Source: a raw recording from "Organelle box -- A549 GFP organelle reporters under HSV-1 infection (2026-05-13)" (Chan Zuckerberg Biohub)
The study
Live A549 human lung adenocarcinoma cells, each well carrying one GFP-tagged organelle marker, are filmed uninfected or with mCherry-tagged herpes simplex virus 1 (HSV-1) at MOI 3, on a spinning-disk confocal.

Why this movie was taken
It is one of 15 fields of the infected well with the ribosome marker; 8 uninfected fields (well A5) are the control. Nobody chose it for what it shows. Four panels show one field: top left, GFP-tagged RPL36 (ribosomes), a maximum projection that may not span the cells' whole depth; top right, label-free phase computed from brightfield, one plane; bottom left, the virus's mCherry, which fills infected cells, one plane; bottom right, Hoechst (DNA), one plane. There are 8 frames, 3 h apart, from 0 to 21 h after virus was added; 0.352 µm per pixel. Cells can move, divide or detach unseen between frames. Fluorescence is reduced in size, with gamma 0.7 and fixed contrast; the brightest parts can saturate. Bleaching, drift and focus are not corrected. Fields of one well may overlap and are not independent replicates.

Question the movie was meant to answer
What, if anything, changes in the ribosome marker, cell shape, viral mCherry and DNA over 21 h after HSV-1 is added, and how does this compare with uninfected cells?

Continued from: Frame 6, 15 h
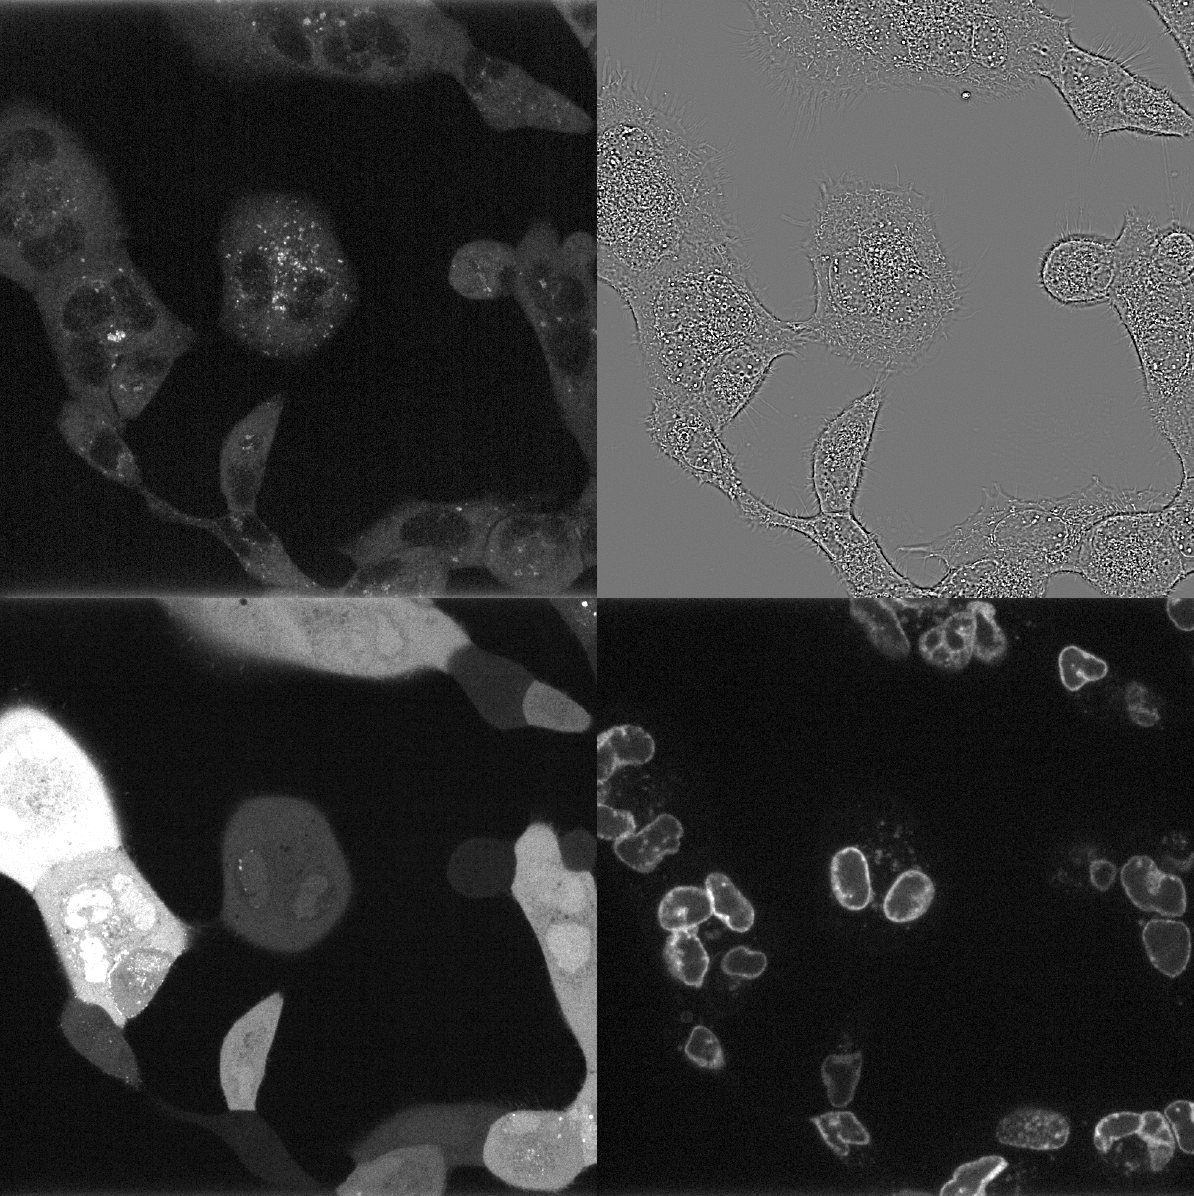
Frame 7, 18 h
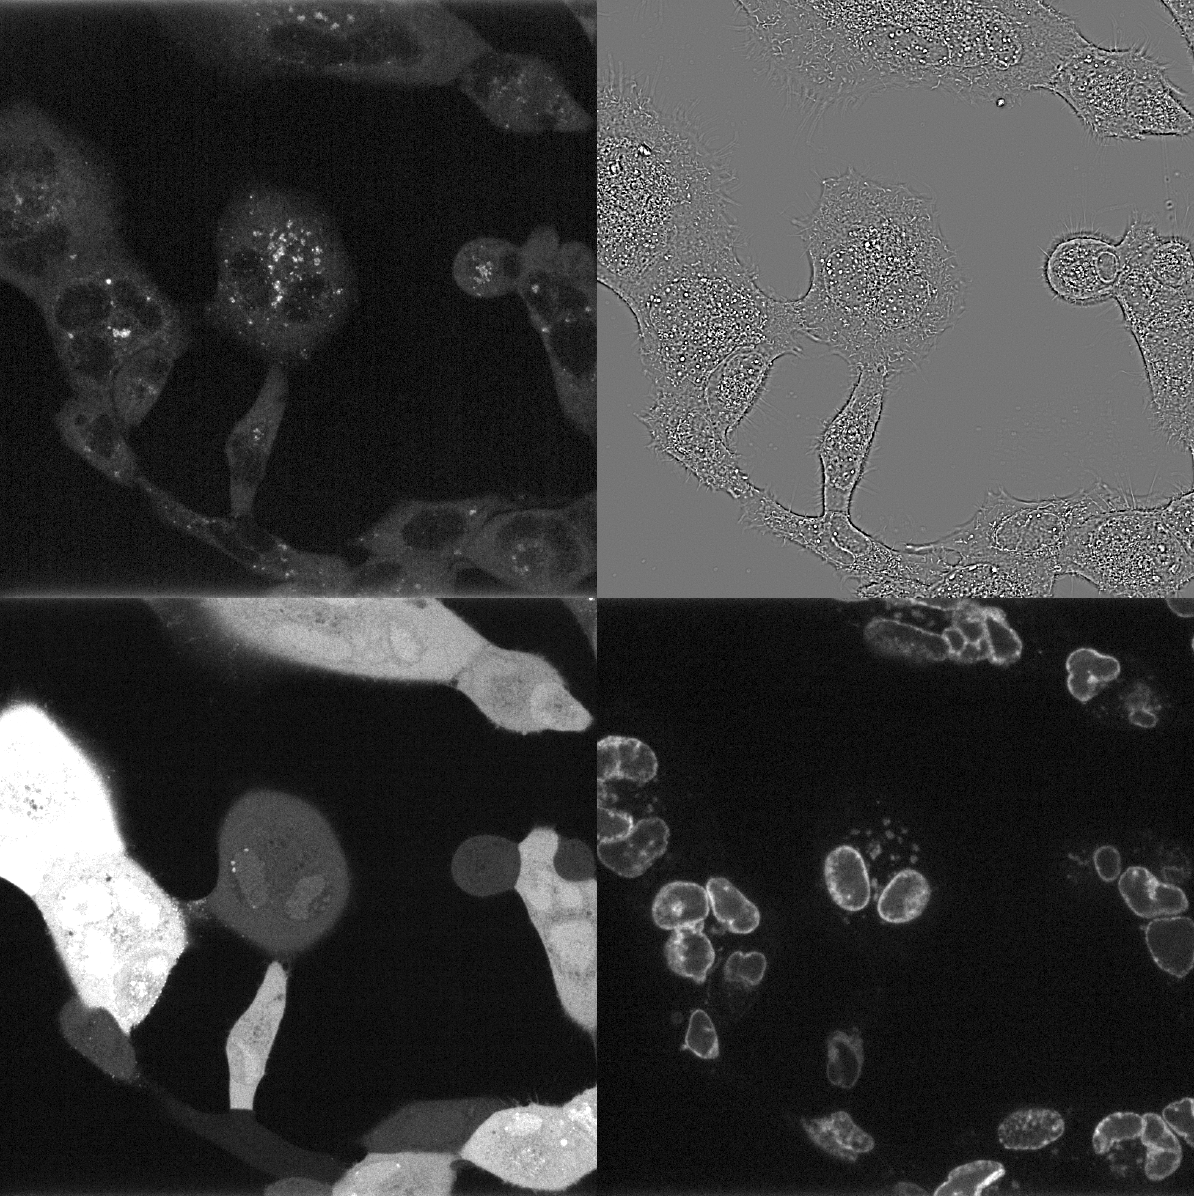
HSV-1 gene expression is still building, fast enough for late cells to catch up with their neighbours without sharing cytoplasm. In the upper-right pair, the cell that was much dimmer for mCherry than both neighbours at 15 h has risen about fivefold and nearly matches them. The tip cell is still brighter, however, and a sharp curved mCherry edge separates the two, so a late burst of expression fits better than the fusion that viral glycoproteins can drive. The left groups' mCherry contrast has also narrowed, although near-saturation hides any mixing. The central cell now touches the left island broadly yet stays dim, so contact alone does not cause mixing.

RPL36 puncta are coarser in the central cell, averaging 3.3 µm² against 2.1 µm² at 15 h, and are newly clustered in the rounded right-hand cell. In the central cell, extranuclear Hoechst spots coincide with the puncta. Signal bleed-through is unlikely, because brighter nucleoli earlier gave no matching Hoechst spots and bright nuclei stay dark for RPL36. The puncta may therefore be lysosomes or autophagic bodies holding ribosomes and nucleic acid, though dye trapped in such bodies would look the same. Bright nucleoli have not returned, and cells remain attached.

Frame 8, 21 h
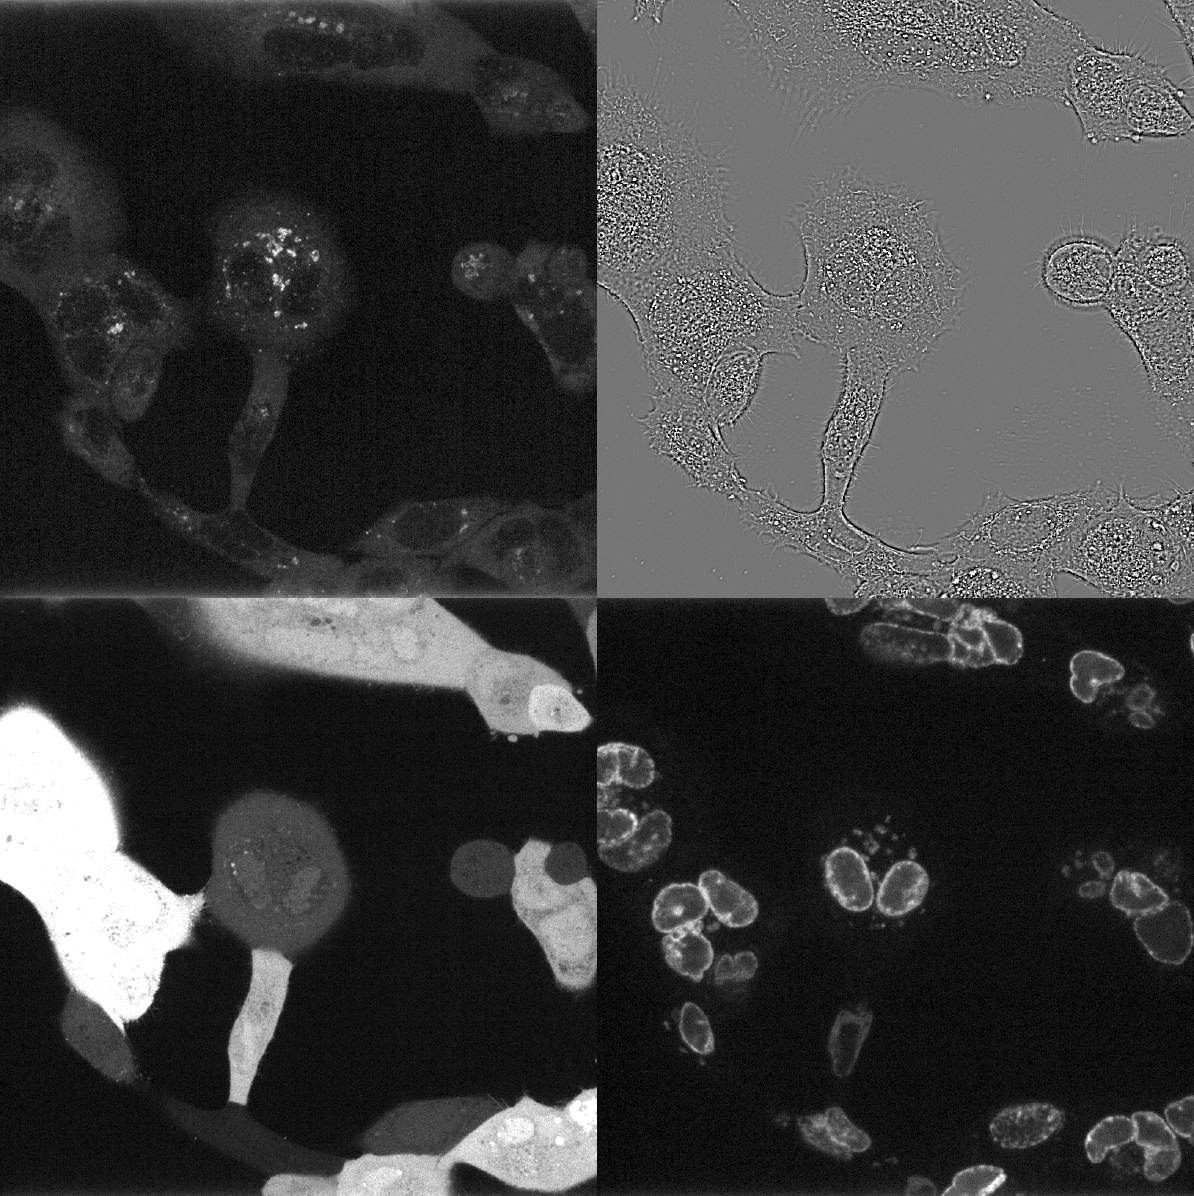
HSV-1 infection is now late but mostly not lytic: nearly all cells remain attached, although the long right-hand cell has withdrawn its lower end into a blunt margin, so adhesion is loosening there. Separate cells stay separate where it can be judged. In the upper-right pair the brighter tip cell keeps a sharp mCherry border and a distinct phase outline, and the spindle cell abuts the central cell broadly with a sharp mCherry step.

The central cell's RPL36 puncta are no brighter themselves, but they stand out as its cytoplasm dims and remain clustered between the nuclei, still coinciding with extranuclear Hoechst spots, as expected if aggregates or degradative bodies hold ribosomal material. Bright nucleoli have not returned. Overall RPL36 is below half its starting brightness. The rounded right-hand cell shows two small Hoechst bodies and specks instead of one oval; nuclear breakdown is possible, but its nucleus looked bilobed at 12 h, so a lobed nucleus shifting through the single plane explains this as well.

Uninfected cells at the same hour keep compact nucleoli, evenly textured DNA and stable RPL36, spread to fill more of the field and still divide. Nucleolar loss, marginal DNA, RPL36 dimming and failure to spread therefore belong to the infected well rather than to culture or imaging alone.

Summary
HSV-1 converts these A549 cells from building ribosomes to hosting viral replication. From 0 to 3 h, RPL36 marks bright nucleoli and two divisions probably finish; no mitotic figure is seen afterwards. Viral mCherry first appears faintly at 6 h in a few cells. Most nucleoli are still compact then, but a labelled right-edge cell already has broken nucleoli and displaced DNA. Many cells retract their margins, some before detectable mCherry. By 9 h about 40% of nuclei lie in labelled cells and about half keep a compact nucleolus, while Hoechst moves to nuclear rims and strands, as expected when replication compartments displace chromatin. By 12 h both changes reach most cells, and by 15 h nearly all carry mCherry. Ribosome assembly has probably failed. Cytoplasmic RPL36 persists, so existing ribosomes could still serve viral translation, but its brightness falls by more than half by 21 h. Some nuclei swell, and RPL36 collects in coarse puncta, most strikingly in the central cell. Some cells respread and touch again, and most remain attached at 21 h, so infection is late but without widespread lysis.

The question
Together with three uninfected fields from well A5, the movie answers most of it. RPL36 loses its compact nucleoli in this field (about three quarters of nuclei at 3 h, a third at 12 h, a quarter or fewer from 15 h) and in two other infected fields, the first of them more slowly. Uninfected nucleoli stay compact (about 65-95% of nuclei throughout). Overall RPL36 falls to about 45% here and 50-55% in the other infected fields, but stays at 97-100% in uninfected ones, so bleaching is not the main cause. Ribosome loss or reduced synthesis of the tagged protein could be; other work finds ribosomal subunits depleted and ribosome assembly factors sequestered during HSV-1 infection (PMC12204162). mCherry rises unevenly from 6 h and is absent from uninfected cells. Marginal DNA starts in one nucleus at 6 h and is widespread by 12 h; uninfected nuclei show little of it. Cell cover in this field falls from about 70% to 50% between 3 and 12 h, whereas uninfected cells spread, divide and increase in number by half or more. Coarse RPL36 puncta are less specific, since small puncta occur in both wells. There is one infected and one control well, so well differences and the cause of each change remain untested.

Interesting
1. The central cell's RPL36 puncta coarsen while extranuclear Hoechst spots come to coincide with them (15 to 21 h). Bleed-through is unlikely, because bright nucleoli and nuclei do not cross between channels, but two other infected fields show no general Hoechst signal at puncta. Lysosomes or autophagic bodies may be collecting ribosomes and nucleic acid, or trapping dye beside aggregates. High confidence in the association in this cell, low in its identity. Test with LAMP1 and LC3 markers, a second ribosomal protein and single-dye controls.

2. The same cell has just-detectable mCherry and one rimmed nucleus at 9 h, and marginal DNA in both by 12 h, yet stays dim for mCherry at 21 h, while others become far brighter. The cell below the left island plateaus similarly from 12 h. Reporter output may depend on genome number, cell volume or a late block. High confidence in the mismatch, low in its cause. Test with ICP8 and late-protein staining, and viral genome FISH, in tracked cells.

3. In the left and top groups, cells with separate borders at 6 h share smooth mCherry around clustered nuclei by 9 h, although sharp steps separate other touching cells to 21 h. Local fusion is plausible, and another infected field has larger multinucleate mCherry domains, but a multinucleate cell also occurs uninfected and touching cells with similar expression are not excluded. Low to moderate confidence. Test with a membrane dye, mixed cells carrying two cytoplasmic colours, and glycoprotein B-deficient virus.

